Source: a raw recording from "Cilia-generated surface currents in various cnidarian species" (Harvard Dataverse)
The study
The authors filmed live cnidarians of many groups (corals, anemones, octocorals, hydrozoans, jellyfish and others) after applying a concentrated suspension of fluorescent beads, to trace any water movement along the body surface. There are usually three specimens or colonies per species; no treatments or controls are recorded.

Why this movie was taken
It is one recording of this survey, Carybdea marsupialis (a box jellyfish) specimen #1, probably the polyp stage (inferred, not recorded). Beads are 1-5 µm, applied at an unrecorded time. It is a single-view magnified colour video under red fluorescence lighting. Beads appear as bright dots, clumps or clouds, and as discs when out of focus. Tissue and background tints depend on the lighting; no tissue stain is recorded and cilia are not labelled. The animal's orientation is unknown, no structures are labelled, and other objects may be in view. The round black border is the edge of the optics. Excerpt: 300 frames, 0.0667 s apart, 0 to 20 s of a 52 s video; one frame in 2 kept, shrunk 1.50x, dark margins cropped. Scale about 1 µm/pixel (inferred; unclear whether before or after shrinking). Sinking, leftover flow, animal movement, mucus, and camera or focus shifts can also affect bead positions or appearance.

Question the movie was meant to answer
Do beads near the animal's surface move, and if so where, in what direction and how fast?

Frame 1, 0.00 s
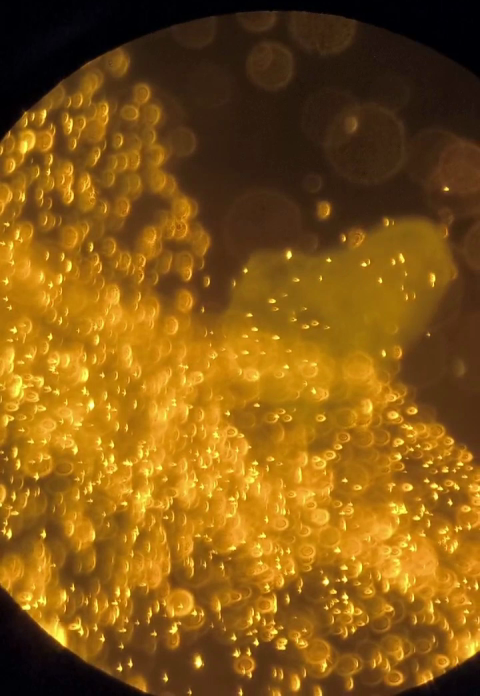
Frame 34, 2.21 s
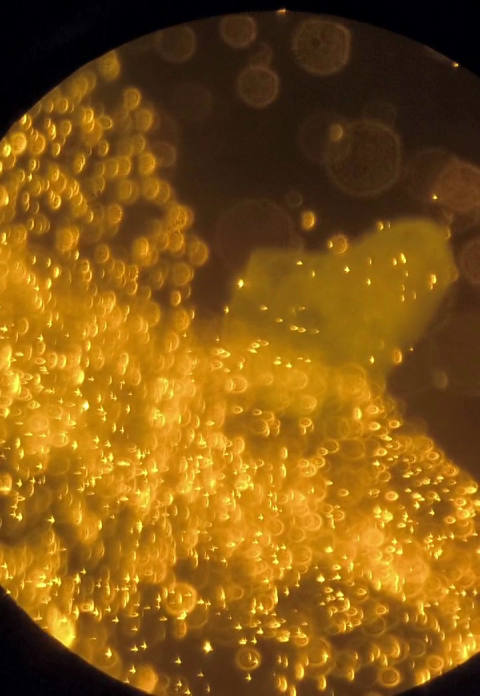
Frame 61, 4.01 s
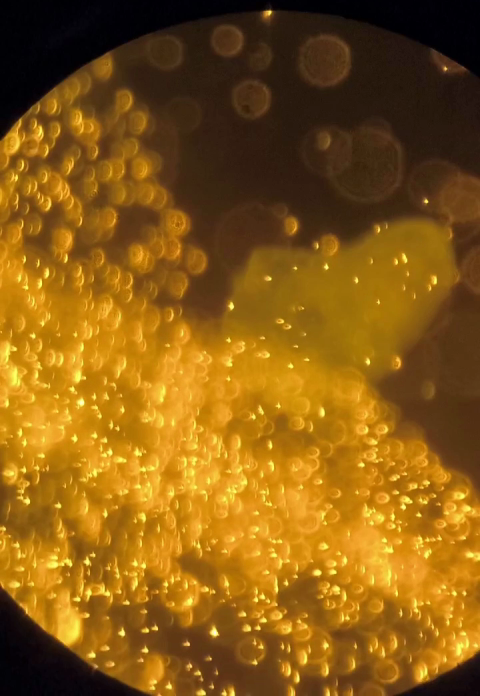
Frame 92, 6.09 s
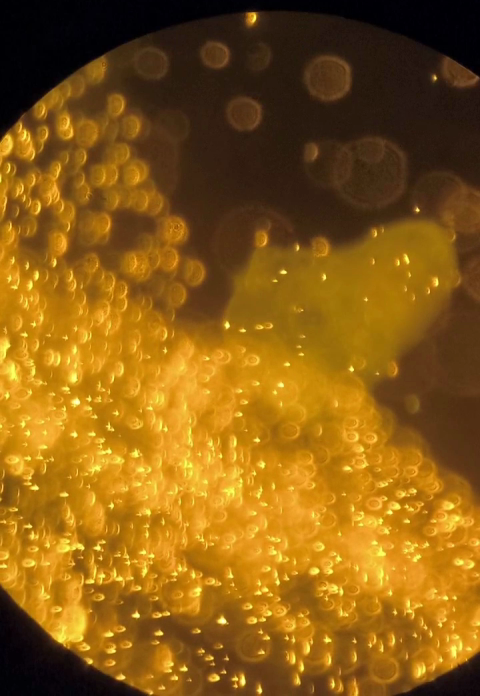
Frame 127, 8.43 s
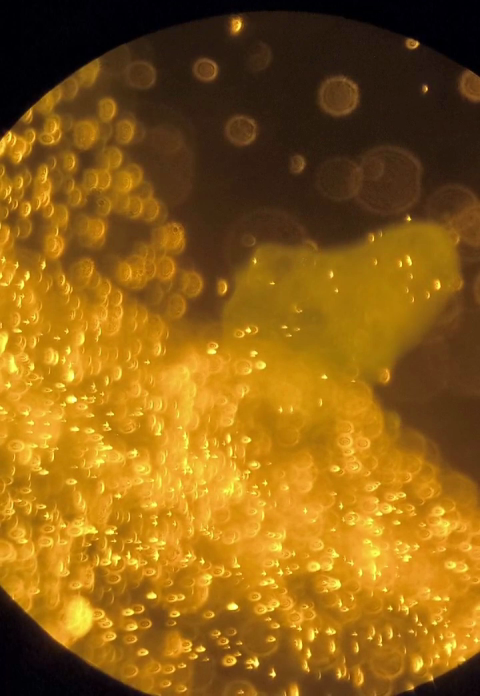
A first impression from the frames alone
Surface paths from opposed sides converge at one site on the polyp and leave as a stream. Frames: beads come round the shoulder and across mid-lobe, and at about 4-8 s also from the base side in the opposite direction. All head for the foot of the exposed flank, then move off into the cloud. The site stays put for most of the 20 s. Knowledge: coordinated epidermal cilia can produce converging surface streams, and in-plane convergence requires outflow in depth or along another path. Inference: this could be a collecting or shedding site, perhaps near a mouth or ridge hidden by the cloud. A simple leftover current would not easily give opposed tissue-hugging paths.

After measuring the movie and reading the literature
Surface currents meet beside a box-jellyfish polyp
In one film of a box-jellyfish polyp, beads moving along the skin from two sides meet near one spot and leave in a stream, most simply because the published foot-to-mouth current is being seen at an angle, though the mouth itself is hidden.

Two tests the claim needs could not be run: arresting the cilia, and filming an inert body of the same shape. The mouth is also hidden. What follows is therefore a flow pattern, with its cause inferred.

In the main movie of Carybdea specimen 1, beads cross the shoulder and turn down the exposed flank, while others run along the lower flank and bend up-left. They meet near x 220-265, y 330-360 and leave down-left. Over the movie, 14 of 17 upper-flank tracks move down and 18 of 31 lower-flank tracks move up; after removing ambient drift the counts are 12 of 17 and 30 of 31. A common meeting zone fits better than shuffled velocities in three of four 5-s windows. The last, with seven tracks, does not. The most inward-flowing of 399 boxes lies on the zone, though 80% of boxes flow inward to some degree. Beads stuck to the lobe move only about 1 px/s, so drift is not the cause.

The first reader's picture needs trimming. The lower approach spans most of the excerpt, not 4-8 s. The streams meet at about a right angle. The zone does not follow the cloud edge, which moved the opposite way in y, but it is not strictly locked to the polyp either. Beads blur on leaving (16 of 19), yet so do control cloud beads (42 of 65), so lift-off is not shown.

Repeats are uneven. Both other specimens show fast streams along two sides of the body. Specimen 3 has net inflow beside the polyp, but its fit beats the shuffle in only two of four windows. Specimen 2, seen lengthwise, has no meeting zone; its flow is longitudinal.

The simplest reading is a foot-to-mouth surface current seen from different angles. Flow along a closed body toward one pole must arrive there from all sides and leave beyond it. Ambient flow probably contributes. Because the images flatten depth, streams at different depths could also appear to meet.

The source paper, PMC13111671, already reports foot-to-mouth currents in Carybdea polyps and maps converging and diverging flow with FTLE. Black corals show ciliary flow climbing to the mouth and then spreading. What remains is a small description: a meeting zone and exit stream in one specimen, possibly already visible in figures I could not see.

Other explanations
1. Leftover or convective flow round a blunt body (about 15% as main cause). For: ambient drift is parallel to the upper stream, and 80% of boxes in the main field and 82% in specimen 3 are net inward. Against: near-tissue speed is several times the ambient; lower-flank tracks run against ambient vertical drift (30 of 31 after subtraction). It probably contributes.
2. Sinking or spreading of the bead cloud (about 4% alone). For: the cloud is thick and its edge retreats. Against: the site and the cloud edge moved in opposite y directions; beads speed up over clean tissue.
3. A shedding or collecting ridge distinct from the mouth (about 5%). For: local zone with an exit stream. Against: a polar current predicts the same, and no structure is visible there.
4. Drift or contraction (under 1%): stuck beads move about 1 px/s.

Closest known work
Nearest: PMC13111671 (opened, passages read), the source paper; same species and apparently the same recordings. Same: mouth-directed surface currents on Carybdea polyps. Left over as new: only the description of a meeting zone with an exit stream in specimen 1.
PMC13319206 (opened, passages read): black corals. Same: ciliary flow climbs to the mouth and spreads laterally, with outward flow at the mouth opening. Differs: colonial hexacorals, PIV.
PMC7200650 (not opened, abstract opening seen): cilia-driven vortices over Porites lutea, compared with arrested cilia. Differs: coral boundary-layer vortices.

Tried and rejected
A colour-ratio threshold for the lobe outline was too noisy, so near-stationary beads served as the polyp reference. Single-cell divergence peaks were too noisy; boxes and a line fit with a shuffle null replaced them. The blur measure was dropped as evidence for lift-off after control beads also blurred (42 of 65). My earlier claim that the full pattern repeats in all three specimens was withdrawn. The box maps average 20 s and flatten depth, so crossing streams at different depths could look convergent; 5-s windows address the averaging but not the depth. Only 20 s of the 52-s video was available. Searches for polyp feeding currents found no closer paper.

